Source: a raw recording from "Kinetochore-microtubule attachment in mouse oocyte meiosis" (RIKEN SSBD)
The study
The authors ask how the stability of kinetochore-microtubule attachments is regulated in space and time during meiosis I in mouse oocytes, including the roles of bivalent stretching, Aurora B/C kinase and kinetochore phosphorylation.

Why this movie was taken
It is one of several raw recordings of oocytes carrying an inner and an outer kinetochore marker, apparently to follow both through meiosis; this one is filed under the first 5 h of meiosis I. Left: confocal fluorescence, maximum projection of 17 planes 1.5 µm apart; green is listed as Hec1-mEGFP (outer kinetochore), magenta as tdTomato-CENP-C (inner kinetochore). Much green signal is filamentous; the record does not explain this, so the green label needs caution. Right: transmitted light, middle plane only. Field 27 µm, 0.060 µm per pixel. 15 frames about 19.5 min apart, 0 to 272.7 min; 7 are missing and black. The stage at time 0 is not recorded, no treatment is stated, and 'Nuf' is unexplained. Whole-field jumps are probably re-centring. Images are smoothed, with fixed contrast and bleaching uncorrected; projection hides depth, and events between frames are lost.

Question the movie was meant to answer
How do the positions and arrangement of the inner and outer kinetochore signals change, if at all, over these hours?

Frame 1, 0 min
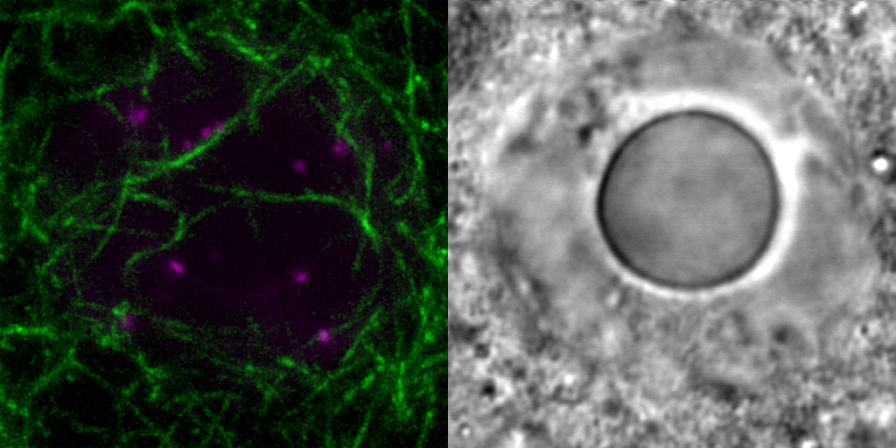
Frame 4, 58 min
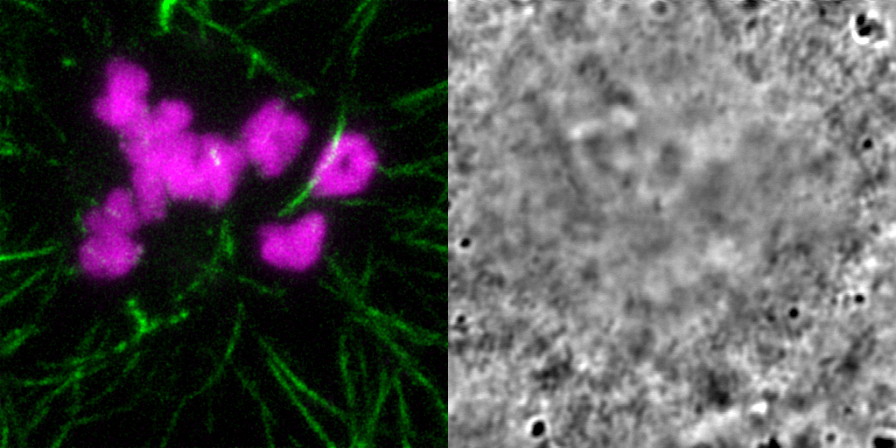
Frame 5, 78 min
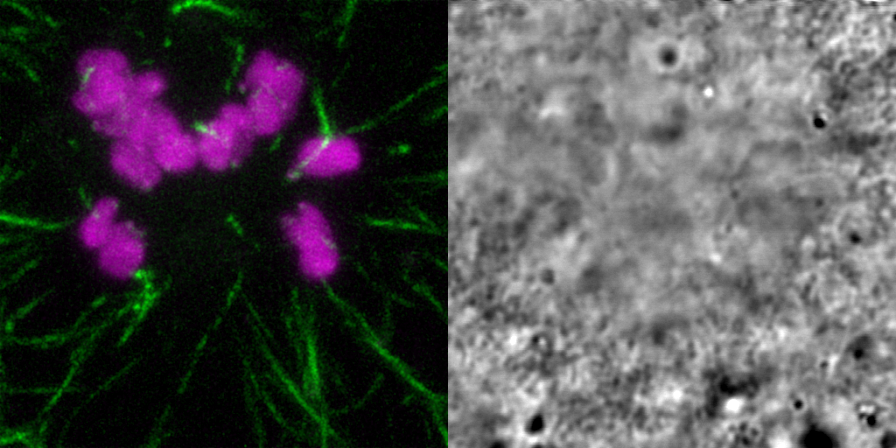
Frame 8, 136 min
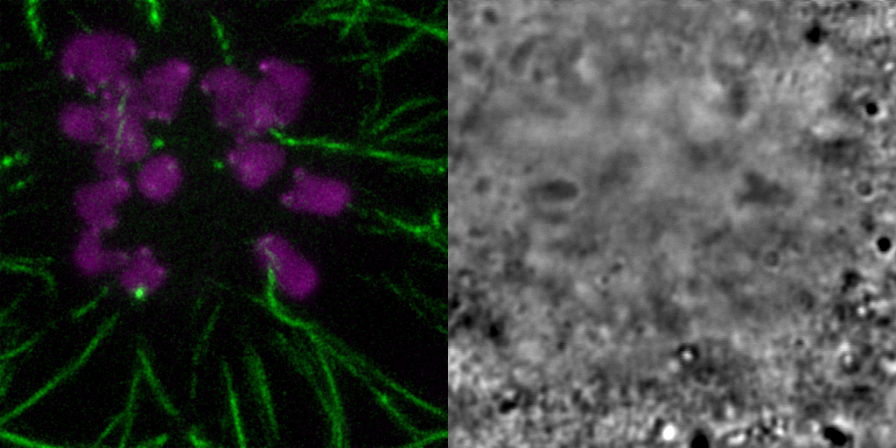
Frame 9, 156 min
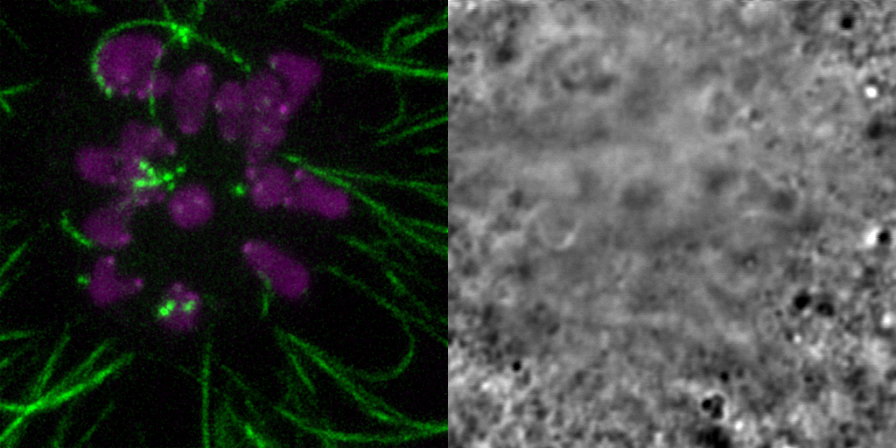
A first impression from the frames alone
Hec1-mEGFP filaments persist through the probable spindle assembly but stay mostly outside the spindle. Seen: filaments surround the nucleus at 0 min and are still present at 273 min, when the smooth, streaked central cytoplasm has few of them. Known: Hec1 is an outer-kinetochore protein, and the spindle should hold the densest microtubules of the cell. A label coating all microtubules should therefore be brightest in the spindle, which is the reverse of what is seen. Inference: the filaments are either Hec1-containing polymers (perhaps with Nuf2, if 'Nuf' means that) or a cytoplasmic microtubule subset stabilised by Hec1. Many bivalents still appear bioriented despite this pool.

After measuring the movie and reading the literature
Kinetochore-protein filaments outside the spindle, usually temporary
In four mouse egg cells made to carry a glowing kinetochore protein (Hec1), the glow formed filaments that were sparser around the chromosomes than in the rest of the cell in 30 of 32 filament-rich frames; the filaments almost vanished within the filmed hours in three cells but stayed in this one, and what they are made of was not tested.

What the filaments are made of could not be tested: no movie has a tubulin label, nocodazole, or endogenous Hec1.

Hec1 belongs at the outer kinetochore. In the two oocytes filmed with an intact nucleus, its green label instead lies on long curved filaments around the nucleus, and CENP-C spots carry essentially no green. In the main oocyte filaments remain in 8 of 8 readable frames to 273 min, and are sparser within the chromosome hull than outside in all 8 (0.058 against 0.260 um/um2 at 136 min). Over four oocytes this holds in 30 of 32 filament-rich frames. The evidence for sparing is directional: sliding the hull over the frame makes its position unusual at the 5% level in only 1 of 8 frames, the intact nucleus, and some filaments overlie the chromosomes.

The first reading needs two corrections. Persistence is peculiar to this oocyte: in 3 of 3 others filmed over similar hours, density in the field falls to 0.003-0.008 um/um2. And the spindle zone is not darker overall: mean green is higher inside in 5 of 8 frames, because diffuse green is higher there. Magenta is diffusely higher too, so this may be soluble protein.

The likeliest account is introduced Hec1, perhaps with Nuf2, coating a stabilised subset of cytoplasmic microtubules. Ndc80 clusters on microtubules, and Hec1 is reported outside the nucleus before breakdown. But the spindle lacks bright decoration, and one MII rod stayed bright for 14 min; a Hec1 polymer therefore remains possible. Projection cannot erase bright filaments, but a dense coated spindle would look diffuse, so weak coating there is not excluded.

The attractive idea that filaments feed kinetochores is not supported. Kinetochore green rises in 4 of 4 oocytes, but is inversely correlated with filament density in 1 of 4, and in three it rises mostly before filaments go or while they persist.

The nearest structures in print are the linear elements of worm oocytes, also transient and outside the spindle, but cortical and vesicle-linked. No passage I read describes Hec1 filaments in mouse oocytes; the source paper's Methods and Figure S2 were unavailable, so it may explain them. What is left as new is a description in four cells expressing a tagged protein, most simply an expression effect. Its practical use is a caution: much of the Hec1-mEGFP signal in early meiosis I may lie off kinetochores (filament share 0.45-0.75 in the first frames).

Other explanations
(1) Hec1/Nuf2 polymer not built on microtubules, or a counterpart of worm linear elements: about 27%. For: stable MII rod, bright filaments sparing the spindle, kinetochore-protein linear elements in worm oocytes. Against: long curved perinuclear array like a cytoskeleton; worm elements need microtubules. Not separable from the best guess. (2) Binding to intermediate filaments or actin: about 10%. For: keratin and vimentin in GV ooplasm and around the spindle. Against: keratin and vimentin are also reported on meiotic chromosomes, where no filament-like green is enriched; no Hec1 affinity found. (3) Autofluorescence, bleed-through or display scaling: about 3%. Against: morphology, same channel marks kinetochores later, green absent from bright CENP-C in L1. Imaging causes of parts of the result: maximum projection can add filaments above or below the spindle to it, and cannot remove bright ones, but a dense, uniformly coated spindle would look diffuse and a ridge detector would miss it, so faint coating there is not excluded. Planes 1.5 um apart can miss parts of filaments. The 27 um field and re-centring exclude distant cytoplasm, so loss means loss from the imaged field. Bleaching alone does not explain the loss, since kinetochore green in the same channel rises or holds. Soluble protein in an organelle-poor zone may explain diffuse spindle green, as magenta is also diffusely higher there. Persistence in the main oocyte through higher expression or slow progress is plausible but untestable: contrast is set per movie.

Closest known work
Nearest opened in this species: PMC3659288: mouse oocytes, Hec1 mostly outside the GV and off kinetochores, punctate at kinetochores after GVBD. Same stage order; no filaments in the passages read. Nearest structure, opened: PMC13245919: C. elegans oocytes form outer-kinetochore linear elements outside the spindle, near NEBD, microtubule-dependent, disassembled in anaphase I. Differs: worm, cortical, vesicle-linked. Its text says such structures occur in oocytes of several species; the passage read names Drosophila. Others: PMC7054225 (opened), review, Ndc80 clustering on microtubules in vitro; PMC12056248 (opened passages), Hec1-GFP in mouse oocytes, no filaments in passages read; PMC7253481 (opened passages), a truncated Ndc80 needs a co-expressed Nuf2 fragment to reach kinetochores; PMC12214816 (opened passages), NDC80-GFP in oocytes, no filaments in passages read; PMC10005782 (not opened). Left as new: only the description of exogenous Hec1 on filaments in mouse oocytes, with variable loss among 4 cells. The search was limited.

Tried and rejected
Persistence as a rule: rejected (0 of 3 other long movies). Filament-to-kinetochore exchange: not supported (1 of 4 correlations; in 3 of 4 oocytes the timing is wrong; total green is not conserved, e.g. L1 falls from 20 to 8). Bleed-through: rejected. Sliding-hull null: supports sparing in 1 of 8 frames only. Unreliable and not used: late in-hull densities in L1, L20 and L26, where inside exceeds outside because kinetochores are detected as ridges; automatic filament shares in L8 and MII for the same reason. Kinetochore green in early frames is approximate, as chromatin texture gives 100-150 false spots.

